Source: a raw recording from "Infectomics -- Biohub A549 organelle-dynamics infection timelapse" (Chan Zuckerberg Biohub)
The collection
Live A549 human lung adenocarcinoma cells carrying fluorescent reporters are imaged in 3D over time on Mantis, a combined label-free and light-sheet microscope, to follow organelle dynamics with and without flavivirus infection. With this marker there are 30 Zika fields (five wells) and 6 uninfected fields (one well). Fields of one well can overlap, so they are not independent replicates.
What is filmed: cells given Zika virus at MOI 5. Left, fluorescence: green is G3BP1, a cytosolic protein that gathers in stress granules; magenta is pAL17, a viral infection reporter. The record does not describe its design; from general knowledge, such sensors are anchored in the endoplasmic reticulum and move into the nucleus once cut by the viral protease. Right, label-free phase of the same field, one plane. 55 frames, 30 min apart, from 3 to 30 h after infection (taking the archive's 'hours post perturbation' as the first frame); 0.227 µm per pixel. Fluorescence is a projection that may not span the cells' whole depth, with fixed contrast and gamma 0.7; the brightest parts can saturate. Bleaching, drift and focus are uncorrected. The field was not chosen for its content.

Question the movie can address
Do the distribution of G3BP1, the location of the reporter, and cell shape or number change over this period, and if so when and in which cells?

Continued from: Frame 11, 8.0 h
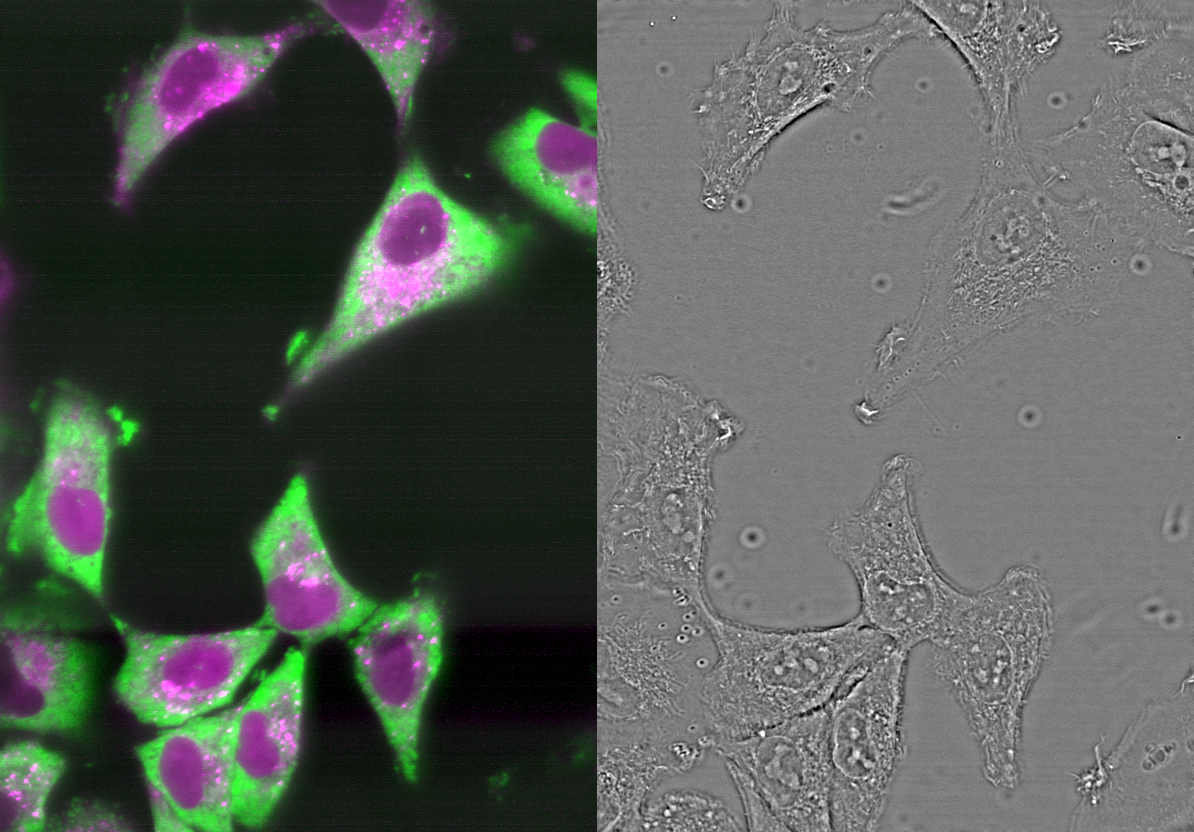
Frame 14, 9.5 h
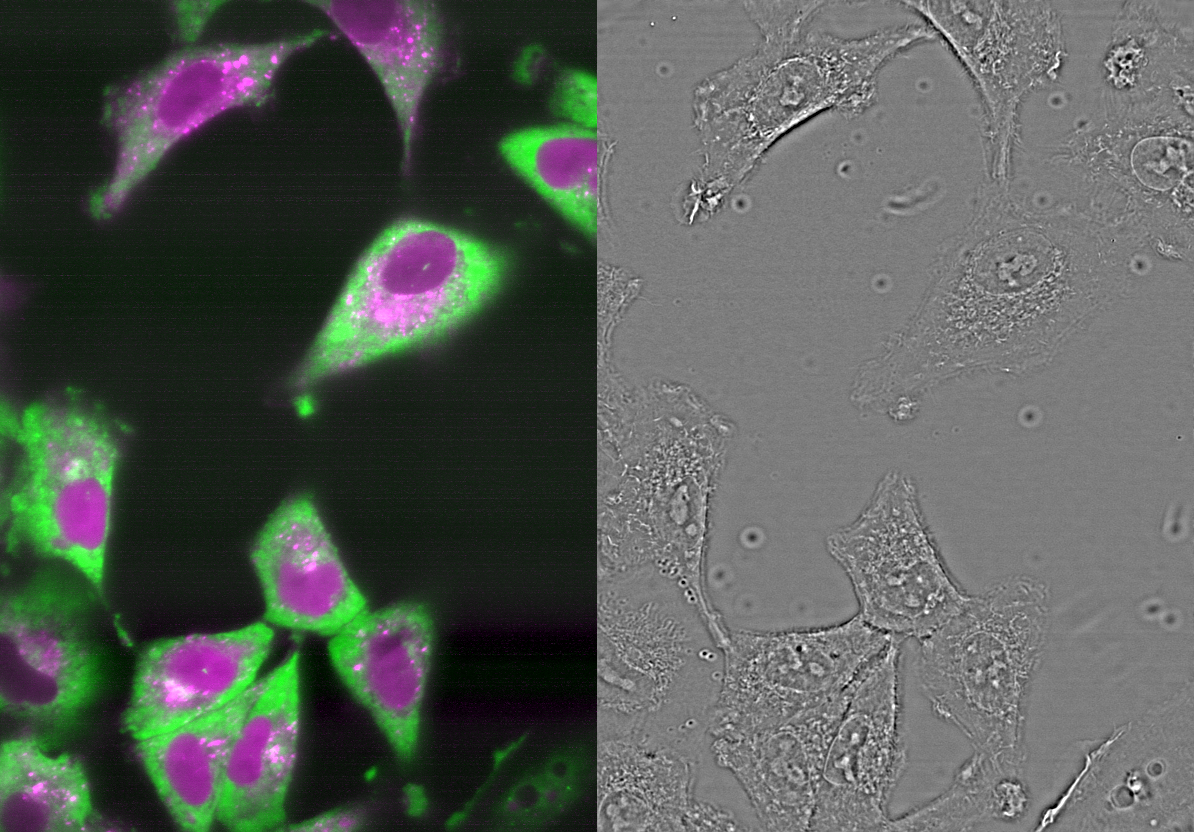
The cells are mostly pulling in and reorganising contacts, while several nuclei begin to collect reporter. The central cell withdraws the G3BP1-rich corner that pointed to the upper cell's tail, most of it between 9.0 and 9.5 h. Its rear rounds and its nucleus shifts about 8 µm toward the narrow front, as if adhesions there had let go, although phase may still show thin lamella at the old contact. The front itself shortens and spreads a small fan.

The upper daughter does not continue into the gap: its tip blunts, and its reporter cluster loosens into puncta as the nuclear notch becomes shallower, suggesting weakened polarity. The left-hand cell of the lower pair packs against its neighbours, consistent with relieved tension.

At the lower right, a G3BP1-poor cell spreads in behind a folded edge. Its round vacuoles exclude G3BP1; large macropinosomes are likelier than viral vacuolation.

Nuclear reporter has risen steadily since 8.0 h, by about a fifth, in the lower pair, the upper daughter and the left-edge sister, but not in the upper-left cell. Early protease cleavage is plausible, since uninfected nuclei stay level with their cytoplasm at this age. A small G3BP1 patch also gathers beside the left-edge sister's nucleus.

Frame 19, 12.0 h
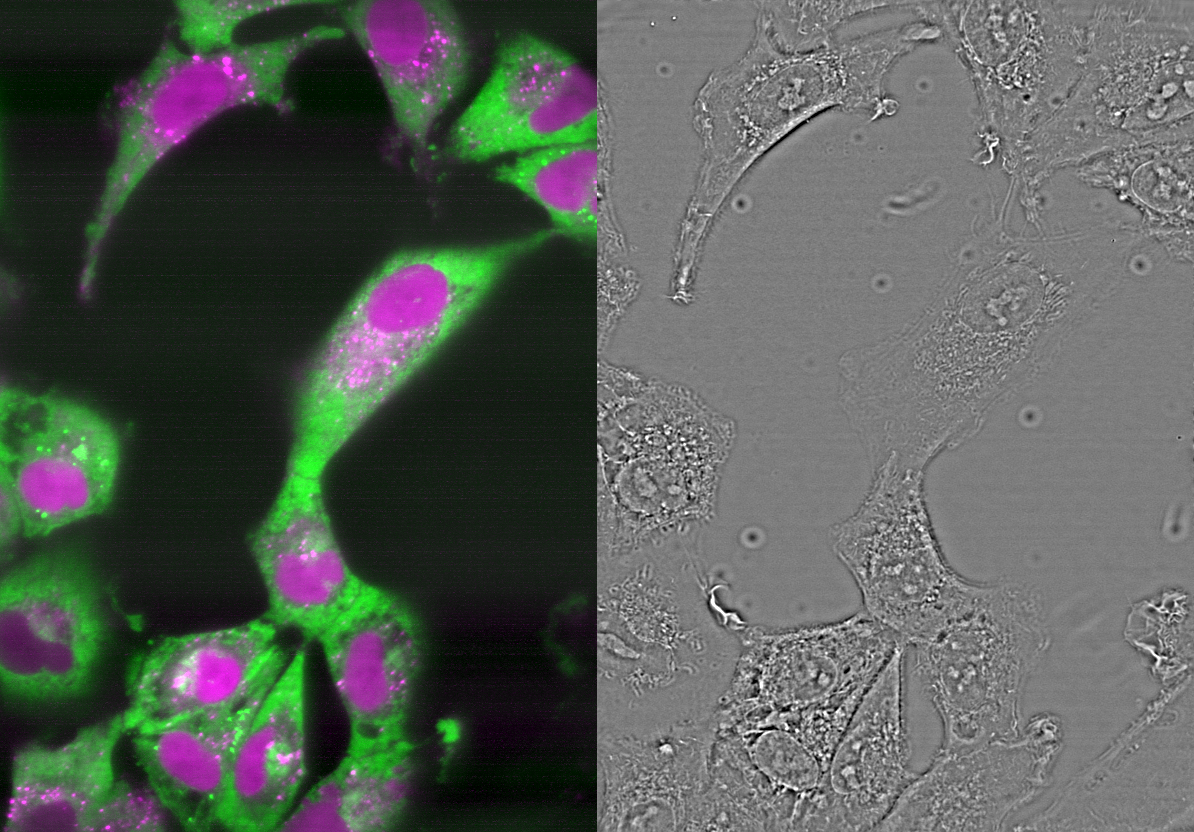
The central cell turns its weak front back into a working one, and the nuclear rise of reporter strengthens and reaches this cell. By 10.5 h the small fan has opened into an arc of G3BP1-marked ruffles. It meets the upper daughter's tip at about 11.5 h, and by 12.0 h thick, G3BP1-rich cytoplasm reaches the contact. The cell's other end reaches the right-edge cells after an earlier process shortened, leaving it elongated between neighbours. The left-edge sister loses its tail and rounds up, probably as the rear adhesions release.

Between 9.5 and 12.0 h nuclear reporter rises about 1.6-fold in the central cell and 1.4-fold in the left-hand cell of the lower pair, while perinuclear reporter does not. Viral protease cleavage is the simplest explanation; changed nuclear height or focus should not favour the nucleus so steadily, and uninfected nuclei show no such rise.

Small G3BP1-bright spots lie near the left-edge sister's nucleus, some visible since 10 h, and others line the upper presumed sister, now beside the lower pair, by 11.5 h. The right-hand cell of the pair gathers a G3BP1 pool in a hollow of its nucleus. All are still only candidate stress granules.

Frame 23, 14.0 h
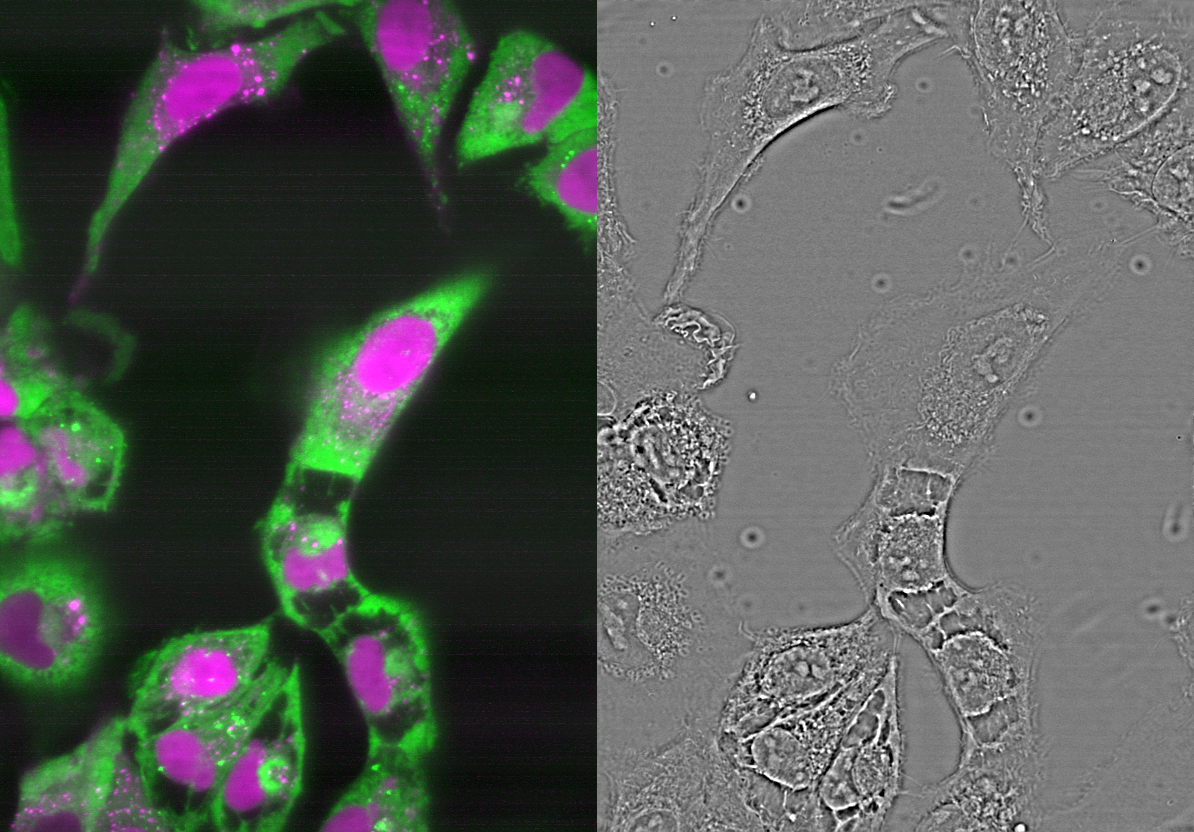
The two daughters of the 6–7 h division now undergo massive vacuolation, the first large change in cell structure that infection could explain. Clear spaces that exclude G3BP1 appear in the upper daughter at 12.5 h, then enlarge and apparently merge. By 14.0 h compartments roughly 10 µm across flank its nucleus, with cytoplasm reduced to cortical rims and thin strands. Its sister follows closely, and vacuoles also open in the lower cells, including the narrow right-hand one. Their persistence and growth no longer fit brief macropinocytosis. Zika causes massive, paraptosis-like vacuolation in other cells (PMC8835863), but methuosis or another stress could look similar, and no marker here identifies the membrane.

The central cell stays unvacuolated and withdraws its rear process, while its nuclear reporter climbs to over twice its 8 h level, strengthening the case for protease cleavage. The daughters' nuclei also gained reporter before they vacuolated, about 1.5-fold in the upper and twofold in the lower between 7.5 and 13 h. Cleavage therefore probably precedes swelling, though a bright nucleus does not predict when swelling starts. G3BP1 spots persist in the left-edge sister and lower cells, and the narrow cell's G3BP1 pool tightens into a ring beside its nucleus.

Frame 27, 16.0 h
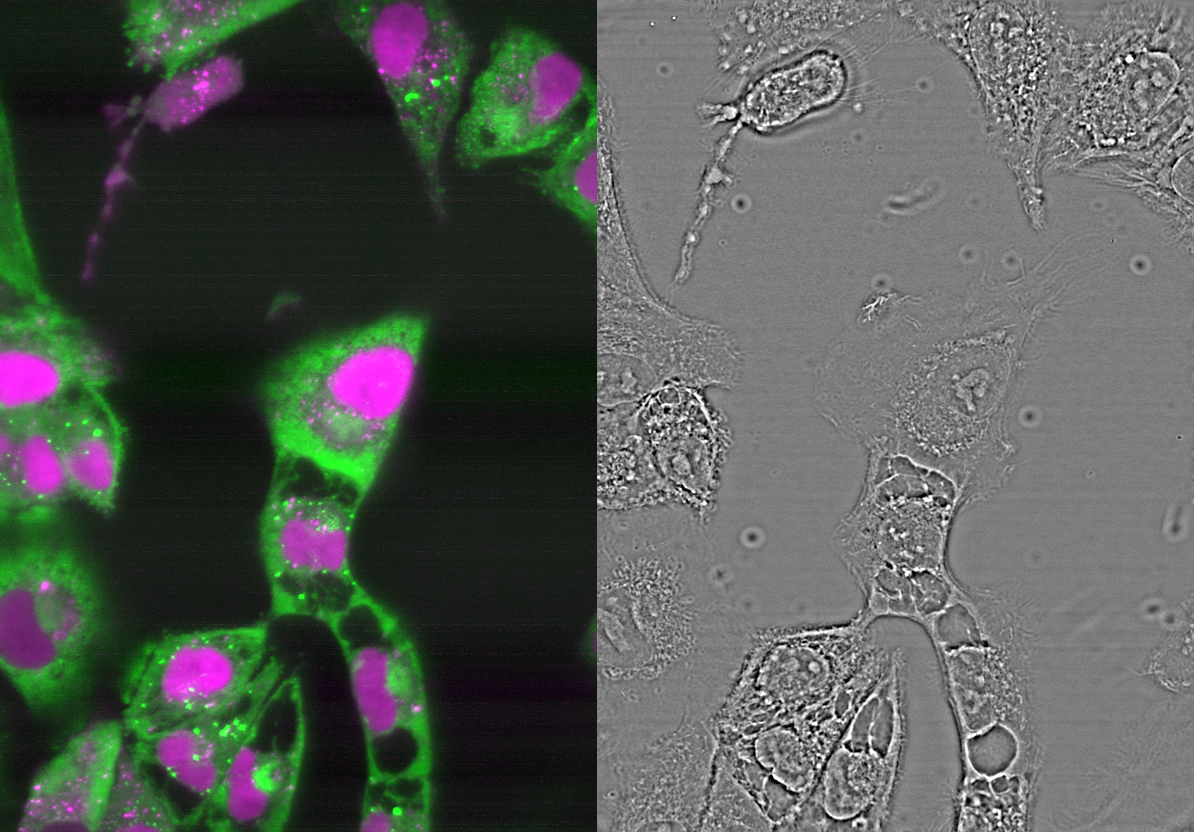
G3BP1 is now condensing in several cells, which makes a genuine stress-granule response more likely. In the tapering cell at the top, bright G3BP1 foci appear by 14.5 h, then enlarge and some elongate by 16.0 h, as expected if granules grow and fuse. They are distinct from the reporter puncta. Foci also multiply in the lower cells, and small ones persist in the left-edge sister. Stalled translation is the simplest explanation, so any viral block on granule assembly is incomplete.

The upper-left cell changes abruptly between 14.5 and 15.0 h: its nuclear reporter spreads through the cell, G3BP1 dims, and the body then contracts, leaving a beaded tail. It may be dying, but envelope breakdown and mitotic rounding looked similar at 6.0 h; two daughters would settle it.

The central cell's nuclear reporter stays very bright, consistent with cleavage, while its pointed end retracts over residual fibres. In the lower daughter, vacuoles consolidate into smooth, round compartments, probably by fusion; the upper daughter's remodel without obvious further growth. Both daughters survive this swelling so far.

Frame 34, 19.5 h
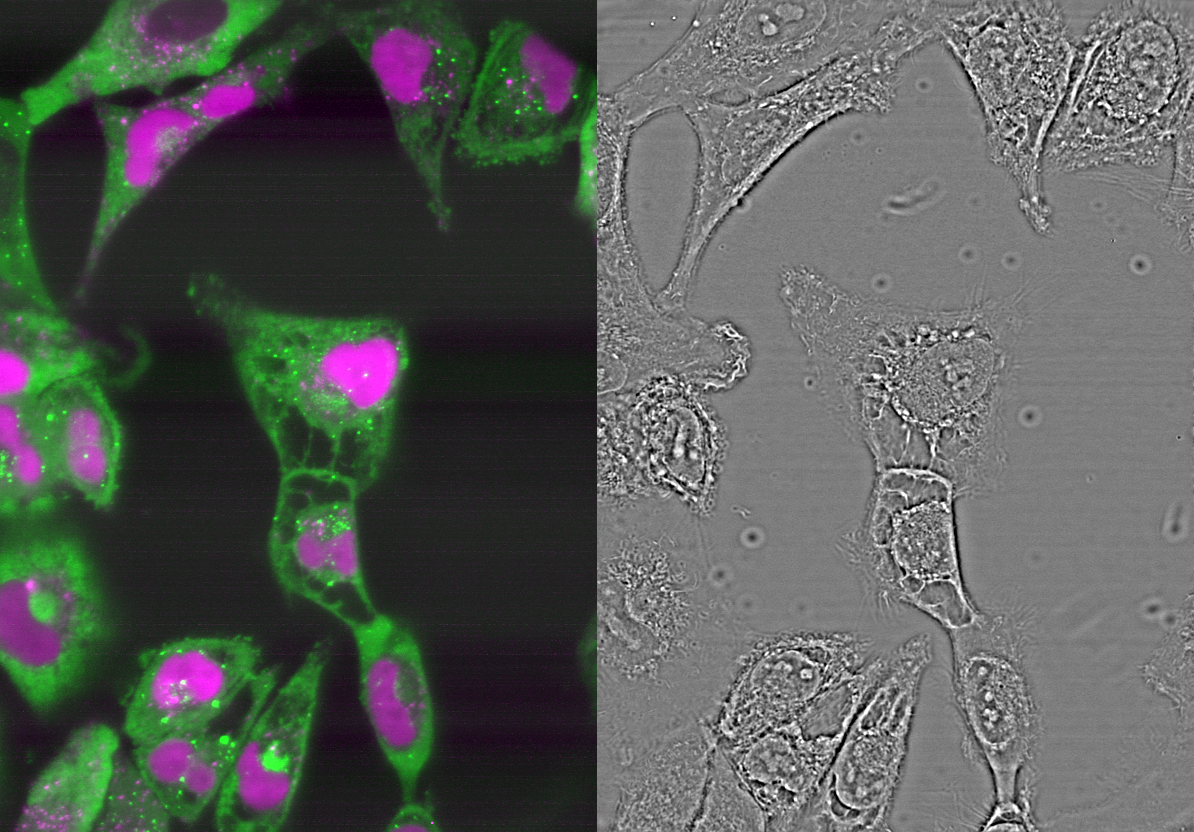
The vacuolation now reaches the central cell, whose bright nuclear reporter suggested protease cleavage hours earlier. It is intact at 17.0 h, but by 17.5 h G3BP1-free compartments open beside the upper daughter and along its opposite margin. They enlarge into spaces crossed by thin cytoplasmic strands, while small G3BP1 foci multiply. This order fits late viral stress, although one cell cannot prove causation.

Vacuolation is reversible: the lower daughter loses its large vacuoles between 17.0 and 18.0 h and regains continuous cytoplasm, perhaps by emptying them outward or resorbing fluid. Swelling therefore need not commit a cell to death. Granules in the tapering top cell also shrink and dim, as expected if translation partly recovers.

The contracted upper-left cell was dividing, not dying, but the division goes badly. By 16.5–17.0 h it has blebbed and split into a large daughter along the old tail and a small one, with nuclei of about 150 and 35 µm² at 17.5 h. Both nuclei concentrate the reporter. A narrow neck still separates the bodies at 18.0 h, yet by 19.5 h no boundary can be seen between them, so the split has probably regressed.

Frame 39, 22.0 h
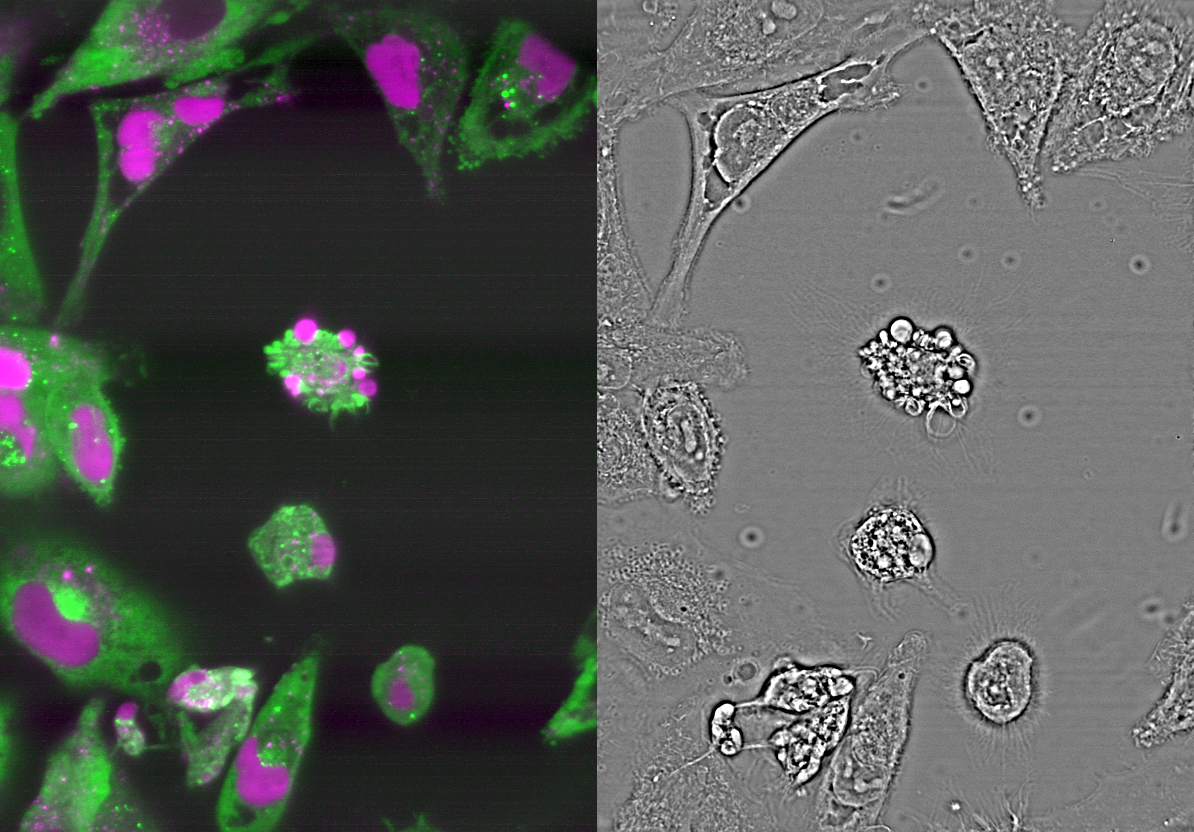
Infected-culture stress now ends in death for several cells, and the form is apoptosis-like. The upper presumed sister, settled beside the lower pair, shrinks and blebs by 20.0 h. The left-hand cell of the pair rounds onto retraction fibres by 20.5 h and breaks into blebs by 21.0 h. The upper daughter follows at 20.5 h, about eight hours after its vacuoles opened. The central cell persists until 21.0 h with a compact G3BP1 mass beside its nucleus, then collapses within half an hour. By 22.0 h its reporter occupies several separate spheres, probably fragments of the nucleus.

Such blebbing and fragmentation argue against pure paraptosis, although no caspase marker confirms apoptosis. The left-hand cell dies with only narrow clefts, so massive swelling may not be required, although the sister beside it carried a space nearly 10 µm across. The right-hand cell of the pair, now a spindle, survives, and by 20.0 h disperses the G3BP1 mass that had lain against its nucleus. The lower daughter rounds by 22.0 h with its nucleus intact, so its fate is open.

New G3BP1-free vacuoles now open in the upper-left cell, whose nuclear reporter was already bright, supporting that order in a second place. The large left cell, still unblebbed, spreads toward the corpses.

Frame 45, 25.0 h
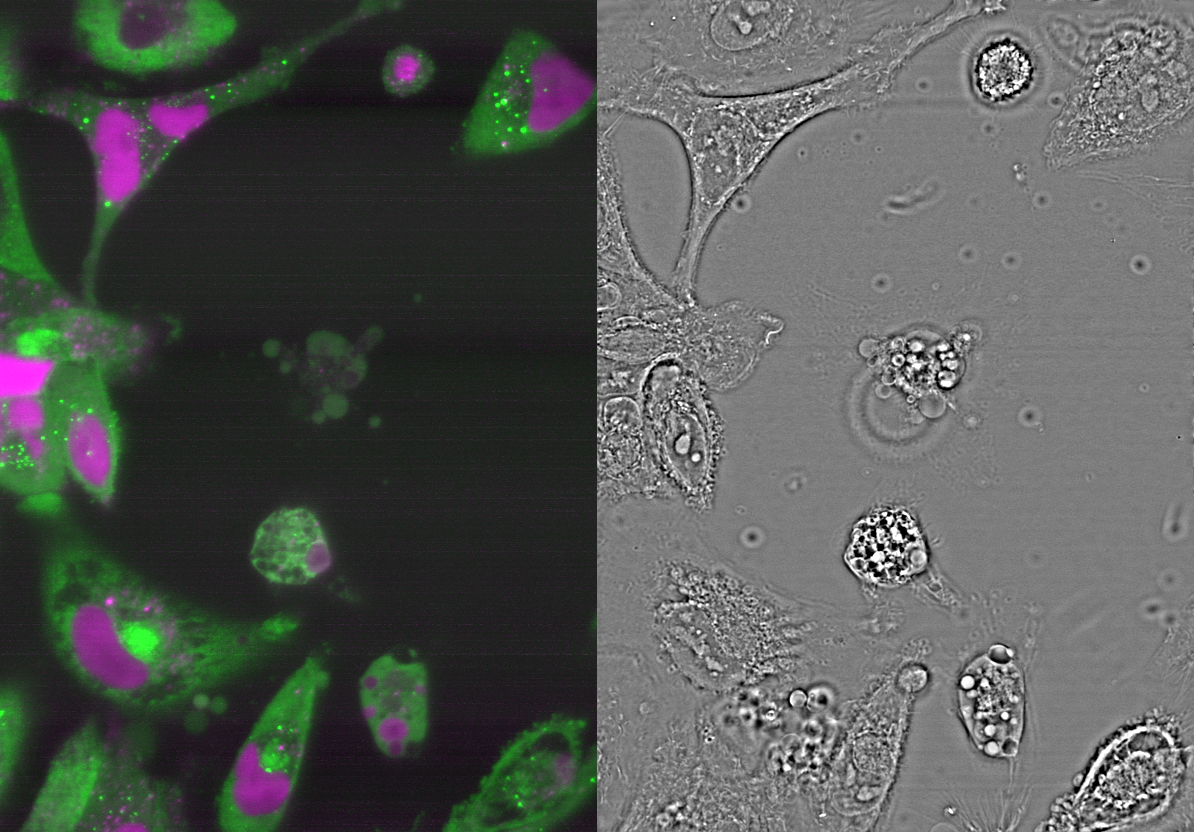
Death spreads to cells that had seemed to recover, and older corpses now lose membrane integrity. The tapering top cell, whose granules had dimmed, collapses into a blebbing body between 22.0 and 22.5 h. The lower daughter blebs in the same half hour, so emptying its vacuoles did not save it. The central cell's contracted corpse keeps its G3BP1 and reporter until 24.5 h, then loses most of both by 25.0 h as pale swollen spheres remain. The remains of the left-hand cell and the sister beside it fade similarly from about 23.5 h. This is probably secondary necrosis: rupture of apoptotic-like corpses that no neighbour cleared.

Vacuolation again reverses in the upper-left cell, by 22.5 h, just as small G3BP1 foci appear there, while a space opens around the lower-right cell's nucleus by 24.5 h. G3BP1 foci persist in the upper-right cell without growing further, consistent with continued translational stress. The large left cell survives and spreads, its growing G3BP1 mass nested against a kidney-shaped nucleus; the spindle cell below regathers the mass it had dispersed. In other A549 cells Zika replication vesicles cluster on one side of the nucleus at the microtubule-organising centre (PMC13288479), but nothing here marks viral RNA.

